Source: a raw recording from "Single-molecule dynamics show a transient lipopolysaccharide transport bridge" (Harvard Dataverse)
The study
The authors use single-molecule TIRF microscopy, which lights only the side of each cell next to the coverslip, to follow labelled subunits (LptA, B, C, D or E) of the machine that carries lipopolysaccharide from the inner to the outer membrane of bacteria (inferred to be live Escherichia coli).

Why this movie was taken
It is one of several recordings comparing labelled LptA with and without arabinose induction of extra wild-type LptC. This is an uninduced control, without arabinose; no stimulus is recorded. Yellow to white: LptA, a periplasmic subunit (tag and dye unknown). Blue: cell bodies from one inverted phase-contrast still taken about 17 s earlier and repeated in every frame, so it cannot show change and may be offset. 150 frames, 0.10 s apart, 0 to 15.2 s, the start of a 51 s recording. The crop is 30.7 µm wide, 0.080 µm per pixel, chosen as spot-rich, smoothed and background-subtracted, with fixed contrast and no bleach or drift correction. Brightness and spot counts cannot be compared between movies. Spots can vanish by bleaching, blinking or leaving the lit zone; some may be dye on the glass.

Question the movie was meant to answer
How do single LptA molecules behave in cells when extra LptC is not induced, as a reference for induced cells?

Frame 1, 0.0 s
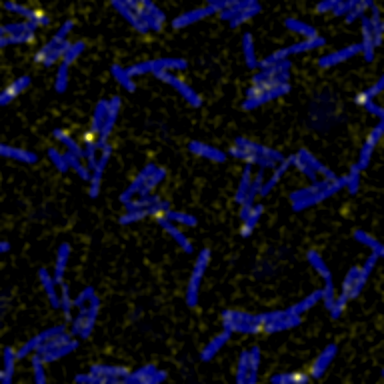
Rod-shaped bacteria, probably *E. coli*, lie singly and in small clusters, each enclosed by two membranes with the periplasm between them. From other work, LptB2FG in the inner membrane uses ATP to extract lipopolysaccharide and pass it to LptC. LptA then carries it across the periplasm as a bridge of stacked β-jellyroll domains to LptD/E, which inserts it into the outer surface (PMC9972910). An LptA molecule could therefore be docked in a bridge, held at one end, or free in the periplasm. Here LptC is not overproduced, so the movie gives the reference for how LptA divides its time among these states before extra LptC alters the supply of inner-membrane docking partners.

At the start, detectable LptA is sparse: roughly ten distinct spots stand out, and most cells have none above background. One molecule sits over the body of a cell and others near cell ends, so no single preferred site is evident. The compact spots fit slow or anchored LptA, because a freely diffusing periplasmic protein would probably blur within about 0.1 s, but one frame cannot show motion. The brightest spot in the close-up lies over the tip of a slim cell, so it may be LptA held at that cell end; dye on the glass beneath it cannot be excluded.

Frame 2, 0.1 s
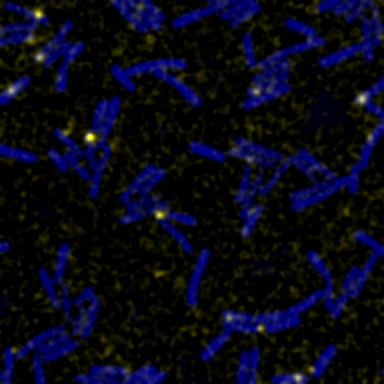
The brighter LptA molecules stay put over this first 0.1 s. The spots over a cell body, near cell ends and at the junctions of touching cells reappear within roughly 0.1 µm of where they were, about as far as localization error alone could move them. A small protein free in the periplasm, at the few µm²/s measured for others, would typically travel close to a micrometre in this time. The visible LptA is therefore probably bound, which strengthens the earlier reading of slow or anchored molecules. One step cannot tell a complete bridge from LptA held only by LptC or LptD/E, since membrane proteins can also move this little. Freely diffusing LptA could be present but too blurred to detect.

A spot at one cell end fades while another at a cluster's edge strengthens, but single-frame flicker or blinking could explain both, so neither shows unbinding or docking. The brightest spot, at the slim cell's tip, also stays, as either bound LptA or dye stuck to glass would.

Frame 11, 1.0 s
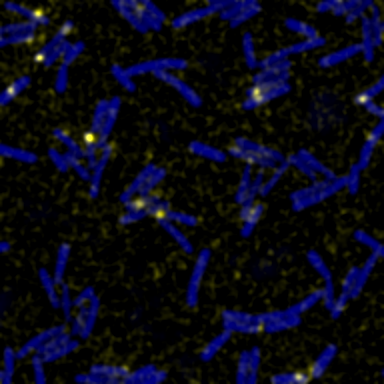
Labelled LptA now shows two behaviours: most bright molecules remain anchored, while a few move or appear within cells. The spots over an isolated cell, at several cell ends and at the central junction hold their positions for about a second, far too long for free periplasmic protein. At one upper-left cell end that was dark at first, LptA appears at about 0.4 s and stays, through binding or recovery of a dark label.

In the central cluster, LptA is compact at 0.5 s, hazy at 0.6 s, and by 0.7 s sits about 1 µm from where it was, beside the steady junction molecule. A mobile LptA may have been captured there, but signal returns at the first place at 0.8 to 0.9 s, so at least two labels are present and blinking could mimic the move.

In the short cell to its right, LptA leaves the lower end after 0.2 s, lies about 0.5 µm along at 0.4 to 0.7 s and reaches the upper part by 0.9 s, where weaker LptA was already held. About 1.4 µm in such small steps suggests one slow molecule, perhaps carried by an inner-membrane partner: a model protein of that membrane diffuses at about 0.4 µm²/s (PMC4276291).

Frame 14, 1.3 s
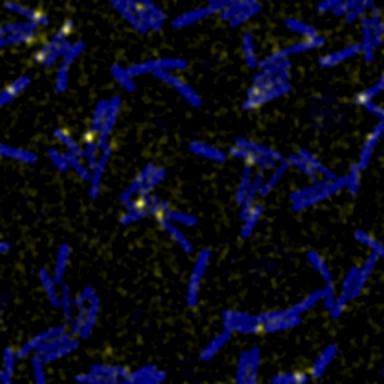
LptA in the central cluster now looks held rather than passing through: the molecule that condensed at about 0.7 s keeps its place through 1.3 s, compact in most frames, beside the junction molecule. About 0.6 s in one place makes a brief pause less likely and supports stable binding, though arrival by docking remains unproven. The two molecules' alternating brightness is within flicker and does not suggest exchange between them.

In the short cell to the right, the LptA that crossed the cell now overlaps the weaker molecule held in its upper part. Capture there and the resident molecule alone cannot be told apart.

In the tightly packed cluster beyond, a bright, slightly elongated LptA signal at 1.0 s resolves into a dimmer molecule that keeps its place and a second signal about 1 µm away at 1.1 to 1.3 s. A mobile LptA passing beside an anchored one would look like this, so no release of the anchored molecule needs to be supposed; blinking neighbours could too. Elsewhere, most LptA stays anchored without LptC induction.

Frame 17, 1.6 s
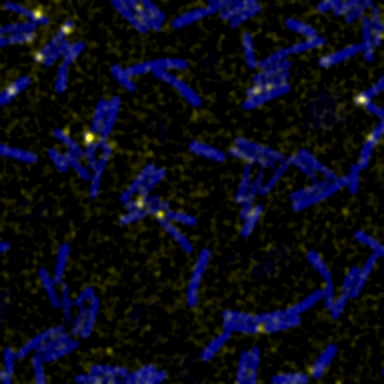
Most detectable LptA stays bound through this interval. The molecules over the isolated cell, at several cell ends and at the central junction hold their places, so those already seen at the start have now stayed put for about 1.6 s. This fits long-lived attachment, but still cannot separate a complete bridge from LptA held at one end.

Some molecules dim. At the edge of the cell group to the right of the central cluster, a clear LptA spot at 1.3 s sinks close to background at 1.5 and 1.6 s without moving. It dipped as low at 0.3 s and came back, so flicker of a molecule that remains bound is likelier than release. At a cell end near the bottom, another spot is lost at 1.6 s, too recently to exclude blinking.

The LptA that condensed in the central cluster dims and looks less compact at 1.6 s but remains in place, so it has not clearly unbound.

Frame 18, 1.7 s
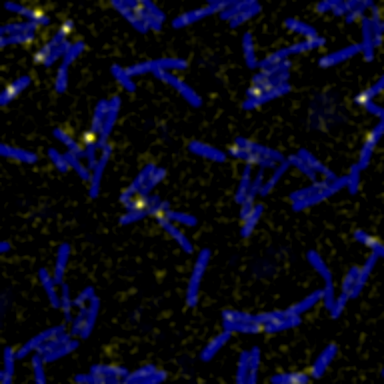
LptA in the central cluster is still bound: the molecule that dimmed at 1.6 s is bright and compact again at 1.7 s in the same place, about 1 s after it first condensed. Its dimming was therefore flicker in the label's emission or its depth in the lit zone, not unbinding. The junction molecule dims slightly without moving, also within flicker.

In the group to the right, LptA brightens at the outer end of a cell, about 1.3 µm from the edge site that had weakened. Weak signal has been held at that end since the start, so this is another anchored molecule flickering up, not a return to the weakened site.

Slightly spread LptA signal appears over a cell at the far right. Mobile LptA slowing down could produce this, but one frame cannot separate it from blinking. In the bottom cell that lost its end spot, weaker signal now lies about 0.4 µm from it, probably a second molecule. The other long-lived molecules stay anchored.

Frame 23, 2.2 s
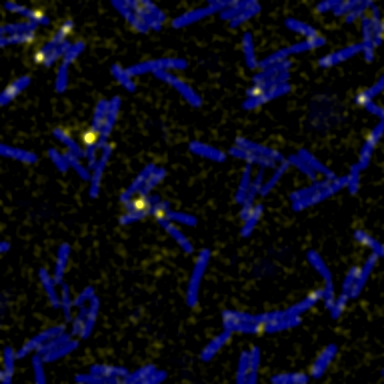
Most detectable LptA remains anchored, while a few cells show the shorter-lived or mobile fraction. The molecules at the upper cell ends and in the central cluster keep their positions, so the one that condensed there at about 0.7 s has now stayed about 1.5 s. Jumps in brightness without movement, including the brightest spot at the slim cell's tip, fit label flicker or depth changes and do not show LptA accumulating.

In the far-right cell, fresh LptA signal shifts about 0.6 µm toward the cell end between 1.7 and 2.0 s, then stays nearby, as a mobile molecule slowing down would; relocation by two blinking labels is possible. In the curved chain of cells near the bottom, new LptA appears near one cell's tip at 1.8 s and is already about 0.4 µm further along by 2.2 s. At 1.8 to 1.9 s, LptA forms an elongated haze along the short cell right of the central cluster, then weakens, probably reflecting mobile molecules.

In the group above that cell, the outer-end site held since the start goes dark at 2.2 s, through release, bleaching or blinking.

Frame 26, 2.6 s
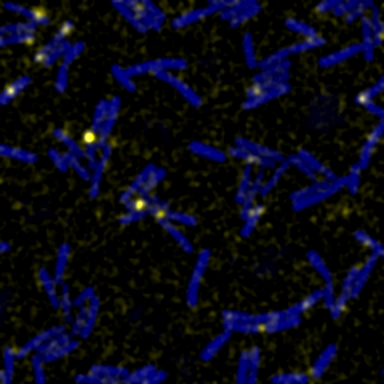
LptA in these uninduced cells still divides into a large anchored pool and a smaller pool that moves slowly. The central-cluster and junction molecules keep their positions, so the one that condensed at about 0.7 s has now been held for nearly 2 s.

In the curved chain of cells near the bottom, the LptA that appeared at 1.8 s runs steadily along its cell, away from the tip, by a further 0.9 µm or so between 2.2 and 2.6 s. It is seen at one place at a time, in steps of 0.2 to 0.5 µm, so one moving molecule explains it better than a row of blinking ones. That is slower than expected for free periplasmic LptA and similar to a model inner-membrane protein (about 0.4 µm²/s, PMC4276291), so LptA may be riding on LptC or LptB2FGC.

LptA at one upper-left cell end dims over several frames without moving. That looks more like flicker or a change of depth than release or one-step bleaching. In the isolated cell nearby, LptA sharpens in place, consistent with continued anchoring.

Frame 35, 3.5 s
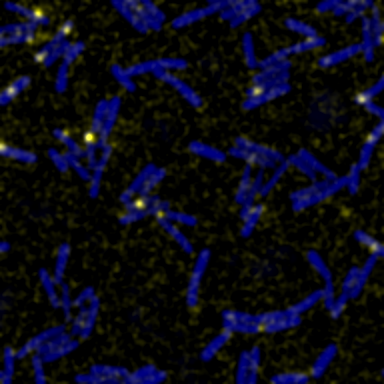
Bound LptA still dominates. The molecule that condensed in the central cluster at about 0.7 s has now been held for nearly 2.8 s, and its junction neighbour and those at several upper cell ends also persist. Attachment therefore often lasts seconds without LptC induction.

In a far-right cell, LptA signal shifts about 0.7 µm toward a contact with a neighbouring cell between 2.6 and 2.9 s, then stays there through 3.5 s. A mobile LptA, perhaps carried by LptC or LptB2FGC, may have become anchored at a bridge site; successive blinking labels remain possible. In the curved chain, the LptA that travelled pauses until about 2.9 s and is lost by 3.1 s, through release, bleaching or leaving the lit zone. At the left-edge cell end, which had been dark, bright LptA appears at 3.4 s and stays, either newly bound or newly emitting.

One flickering label keeps its place about 1.5 µm from any cell outline, so it is probably stuck to glass. Immobility alone cannot establish Lpt binding, although nearly all bright spots do lie on cells.

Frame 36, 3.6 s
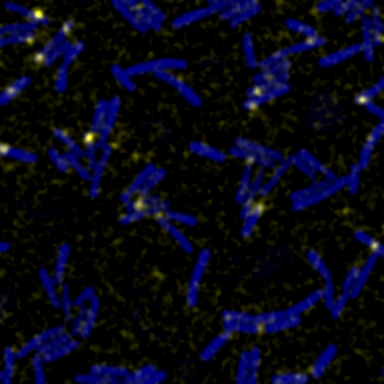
Bound LptA keeps its places over this 0.1 s. The molecule in the central cluster dims and spreads slightly, and its junction neighbour also weakens, but neither moves away. The central molecule recovered from a similar dip at 1.6 to 1.7 s, so flicker is likelier than unbinding.

In the cell group to the right, weak, spread LptA signal near the upper end of a short cell becomes brighter and more compact at that end, and another faint signal sharpens where cells meet higher in the group. Mobile LptA slowing as it finds a partner could do this, as could brighter emission from molecules already bound there.

At a cell end in the packed cluster above, LptA appears about 1.2 µm from a molecule that stays put, so it is a separate molecule rather than that one relocating. Whether it docked or simply became visible depends on whether it persists.

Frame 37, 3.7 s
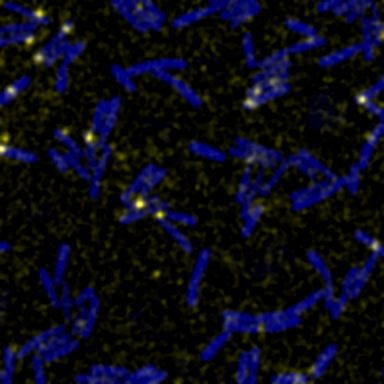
LptA in the central cluster is still bound, about 3 s after it condensed there. It and its junction neighbour both become bright and compact again in their old places, so the dip at 3.6 s was flicker, as suspected, not unbinding.

The possible captures in the group to the right look less secure. LptA at the upper end of the short cell falls back to a weak signal, and the one that had sharpened where cells meet higher up spreads into haze along the cell. Neither stayed compact beyond about 0.1 s, so a brief encounter with a partner or plain flicker fits better than stable docking.

In the packed cluster, the LptA that appeared at a cell end remains there while its neighbour also holds, and hazier signal strengthens over an adjacent cell. Persistence mildly favours a bound molecule, but two frames cannot show that it arrived by docking. The other anchored molecules keep their places.

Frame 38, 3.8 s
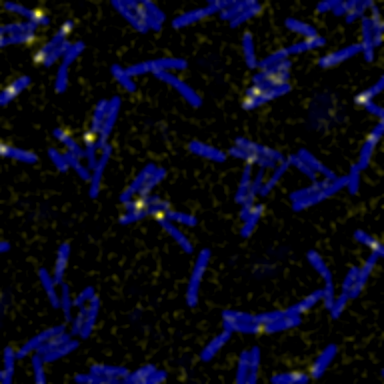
LptA stays mostly bound across this interval. The molecules in the central cluster, at its junction and over the isolated cell hold their places.

In the packed cluster, LptA at the cell end has now persisted for about 0.2 s and is compact beside its steady neighbour. This favours two separately anchored molecules, although arrival by docking remains unproven. The adjacent cell still carries only broad signal, which could be mobile LptA or several unresolved molecules.

In the group to the right, LptA sharpens again where the cells meet, near the site that blurred at 3.7 s, and signal also strengthens at the short cell's upper end. My reading of a brief encounter is therefore less secure: a weakly emitting molecule that stayed bound, or repeated short captures, would fit as well.

LptA at one upper-left cell end dims in place. The off-cell label that flickered about 1.5 µm from any cell has also gone dark, showing that signal can vanish without any sign of LptA release.

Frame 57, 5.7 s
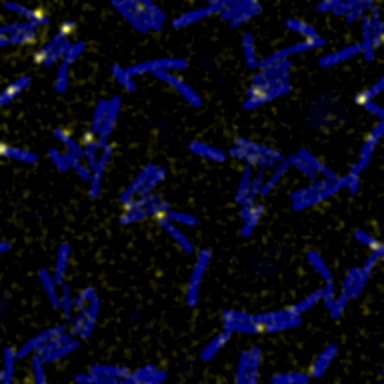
LptA's longest-followed attachment with a visible start ends here: the molecule that condensed in the central cluster at about 0.7 s is still bright at 5.0 s but gone at 5.1 s and stays gone at 5.7 s. It was held for about 4.3 s, and this absence outlasts its earlier dips. Unbinding from a bridge partner followed by fast diffusion could explain it, but bleaching, a long dark state or leaving the lit zone fits equally well, so 4.3 s is a minimum for attachment. Faint LptA about 1 µm away at 5.7 s need not be the same molecule, because signal near that site coexisted with it at 4.1 s.

In the packed cluster, the cell-end LptA shifts about 0.5 µm toward its steady neighbour at 4.0 s, and the neighbour's site is unusually bright until 4.4 s. It may have moved in beside that molecule, so my reading of two anchored molecules holds only briefly. In a short cell below the curved chain, LptA appears at about 4.4 s and then stays put.

Two sites probably hold more than one label: the upper-left cell end that lit up at 0.4 s jumps in brightness at 4.7 s, while the brightest spot has dimmed, unevenly, without going dark.

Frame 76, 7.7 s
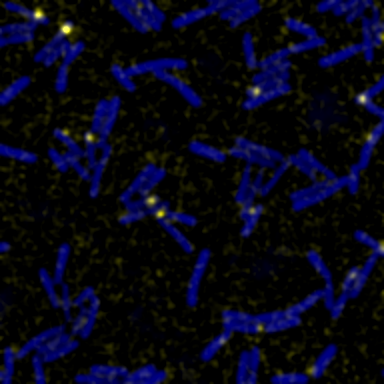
Several long-held LptA molecules disappear here, while new ones turn up in cells that had lost theirs. The molecule anchored in the isolated cell since the start is gone at 5.9 s, one at an upper-left cell end goes by 6.2 s, and the bright one at the left-edge cell end is gone by 7.4 s. These three vanish without prior displacement, which fits bleaching or release into fast periplasmic diffusion. The far-right molecule behaves differently: after about 3 s at the cell contact it shifts roughly 0.6 µm further along at 5.9 to 6.1 s before it is lost, as if its anchor let go while a mobile partner still held it.

In the upper-left group, hazy LptA signal at 6.7 s condenses about 1.6 µm from the lost molecule, holds to 7.3 s, then disappears: perhaps a short-lived capture. In the packed cluster, extra LptA flickers in two neighbouring cells from 6.2 to 7.1 s, sometimes in both at once, so these are separate molecules. In the central cluster, LptA reappears at 7.1 s and by 7.7 s lies about 0.9 µm along the cell, so this molecule is moving slowly rather than docked.

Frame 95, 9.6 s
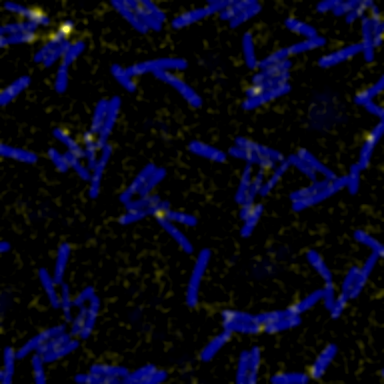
LptA in the central cluster goes on moving without docking. Between 7.7 and 9.1 s it wanders back and forth over about 0.8 µm, in steps near 0.2 µm per 0.1 s and dark in a few frames, while the junction molecule beside it barely moves, so drift cannot explain the motion. This is far slower than expected for free periplasmic protein. It fits LptA carried by an inner-membrane partner such as LptC or LptB2FGC and not yet fixed in a bridge, although blinking neighbours could contribute. It is gone at 9.3 and 9.6 s, through release, bleaching or a dark state.

In the right-hand short cell, extra LptA appears about 0.5 µm or more from the upper-end molecule at 8.3 to 8.4 and 8.9 to 9.2 s. The resident molecule is still there afterwards, so a second, mobile LptA is the simpler reading.

Two anchored molecules are lost at 8.2 to 8.3 s without first moving: one held at a far-right cell end since the start, and the one in the short cell below the curved chain, after nearly 4 s. Those in the packed cluster and curved chain hold their places, so firmly anchored and slowly mobile LptA coexist without LptC induction.

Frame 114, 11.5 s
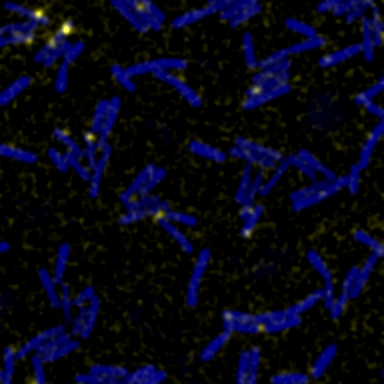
LptA still splits between lasting anchorage and brief visits. The central-junction molecule and the steady ones in the packed cluster and curved chain hold their places. The junction site has therefore stayed occupied for over 11 s, as expected for a stable attachment, although an unseen replacement there is possible.

In the cell group around the brightest spot, extra LptA signal appears about 1 µm along one cell from 10.0 to 11.2 s, then is lost, while LptA at that cell's end remains. A second, loosely held molecule explains this better than movement of the first.

Along the curved chain's outer cell, mobile LptA is back: it drifts at 9.6 to 10.3 s and lies about 1 µm further along at 10.8 to 11.1 s, perhaps one molecule with dark gaps.

In the right-hand short cell, LptA spreads toward the lower end at 10.6 s, recedes, then is compact there at 11.5 s. The upper site remains occupied, so at least two molecules are present; docking at the lower end is unproven.

At the packed cluster's edge, LptA seen at 10.6 s fades by 11.2 s. In the left-edge cell, LptA signal lasts only from 10.7 to 10.9 s. Both suggest mobile or briefly captured molecules, though blinking could contribute.

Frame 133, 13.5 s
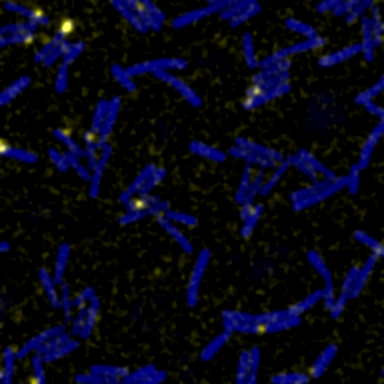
The central junction site, occupied since the start, empties: LptA is present at 12.6 s but missing from 12.8 s through 13.5 s. Bleaching, a dark state or release could explain this, so over 12 s is a minimum for occupancy, not a measured lifetime.

Nearby, weak LptA at 11.7 to 11.8 s gives way by 12.1 s to brighter signal roughly 0.8 µm away, which becomes compact and stays within about 0.2 µm through 13.5 s. It sits within about 0.1 µm of the place where LptA was held from 0.7 to 5.0 s. A fixed capture site, such as an LptD/E complex, may therefore have taken LptA up again, though the same label leaving a long dark state would look similar. It coexists with the junction molecule at 12.1 to 12.6 s, so that molecule did not simply hop across.

In the packed cluster, a second LptA lies about 1.2 µm from its steady neighbour from 12.0 to 13.0 s, with gaps, then is lost. Signal at the right-hand short cell's lower end comes and goes, arguing against stable docking there. The left-edge cell end regains bright LptA by 13.5 s, so either new binding or label recovery can refill a dark site. A cell at the bottom left gains bright LptA from 11.6 s that then stays.

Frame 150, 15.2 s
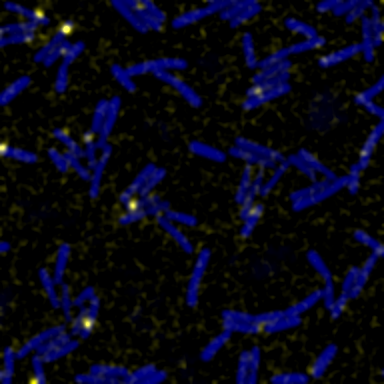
LptA's second stay at the central-cluster site ends after about 1.8 s: it is compact through 13.8 s and missing from 14.1 to 14.6 s. Only faint signal precedes a bright molecule at 15.2 s, about 0.5 µm from the old site. A slowly mobile LptA passing through a dark state could do this, as could a second molecule.

In the lower-left group, LptA appears at about 13.6 s and keeps its place through 15.2 s despite flicker. That favours a bound molecule, though its docking was not seen. In the upper-left group, LptA brightens at 14.3 s, shifts by about 0.5 µm, then stays nearby but dimmer, perhaps loosely tethered.

In the packed cluster, the cell-end site that had refilled by 13.5 s empties again by 14.1 s while its neighbour persists, so repeated docking or a blinking bound label remains possible. Without LptC induction, visible LptA combines anchored molecules, slow movers and brief visits, but disappearance alone still cannot measure release.

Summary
LptA links the two membranes of these cells: from other work, it docks between LptC at the inner membrane and LptD/E at the outer membrane, forming a bridge for lipopolysaccharide (PMC9972910). Without LptC induction, most detectable LptA in this field stays anchored. Molecules at one upper-left cell end, in the packed cluster and in the curved chain of cells barely move, their sites staying occupied from 0 to 15.2 s, and the central junction is occupied until 12.6 s. A smaller fraction comes and goes. In the central cluster, LptA settles at about 0.7 s and is gone at 5.1 s; the same spot is occupied again from 12.1 to 13.9 s. Other molecules move slowly: along a short cell (0.2 to 0.9 s), along the curved chain's outer cell (1.8 to 2.7 s) and back and forth in the central cluster (7.1 to 9.1 s). Their motion, roughly 0.2 to 0.5 µm²/s, is far slower than expected for free periplasmic protein and close to a model inner-membrane protein (0.4 µm²/s, PMC4276291), so a membrane partner probably carries them. In a far-right cell, LptA moves, is held for about 3 s, then moves on before it is lost. Most other long-held molecules vanish without first moving, through release, bleaching, a dark state or leaving the lit zone.

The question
The movie answers it partly. Without extra LptC, visible single LptA molecules here are mostly anchored for seconds (compare 0.0, 1.6, 3.6 and 7.7 s), while a minority move slowly or are seen only briefly. By 15.2 s some sites are still occupied and others have emptied or refilled. Nearly all bright spots lie on cells, which cover only about a third of the field, so dye on glass is probably a minor part. Two other uninduced recordings show a larger share of moving molecules, so one field cannot set the reference value. The movie cannot say which partner holds LptA, how long binding truly lasts, or how much fast, free LptA goes undetected. Any effect of LptC requires many uninduced and induced recordings, analysed by the same tracking.

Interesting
1. LptA reappears where it was lost. The central-cluster site is filled from 0.7 to 5.0 s and again from 12.1 to 13.9 s, within about 0.1 µm, and the left-edge cell end is bright from 3.4 to 7.3 s and again from about 13.4 s. A lasting LptD/E site could capture successive molecules, but one blinking label fits too. Confidence is low. Labelling LptA with two dyes and co-imaging LptD would show whether different molecules return to one site.

2. Some LptA moves at the speed of an inner-membrane protein, and one molecule alternates between moving and being held (far-right cell, 1.7 to 6.2 s). It may ride on LptC or LptB2FGC before and after a bridge forms. I am moderately confident of slow motion, but less so of the carrier. Two-colour tracking with LptC, and LptA mutants unable to bind LptC, would test this.

3. Long-lived LptA often sits near cell ends and cell contacts. Bridges might be enriched there, but crowded cells and the offset still could create this impression. Confidence is low. Mapping many isolated cells with simultaneous outlines, plus an unlabelled-LptA dye control, would test it.

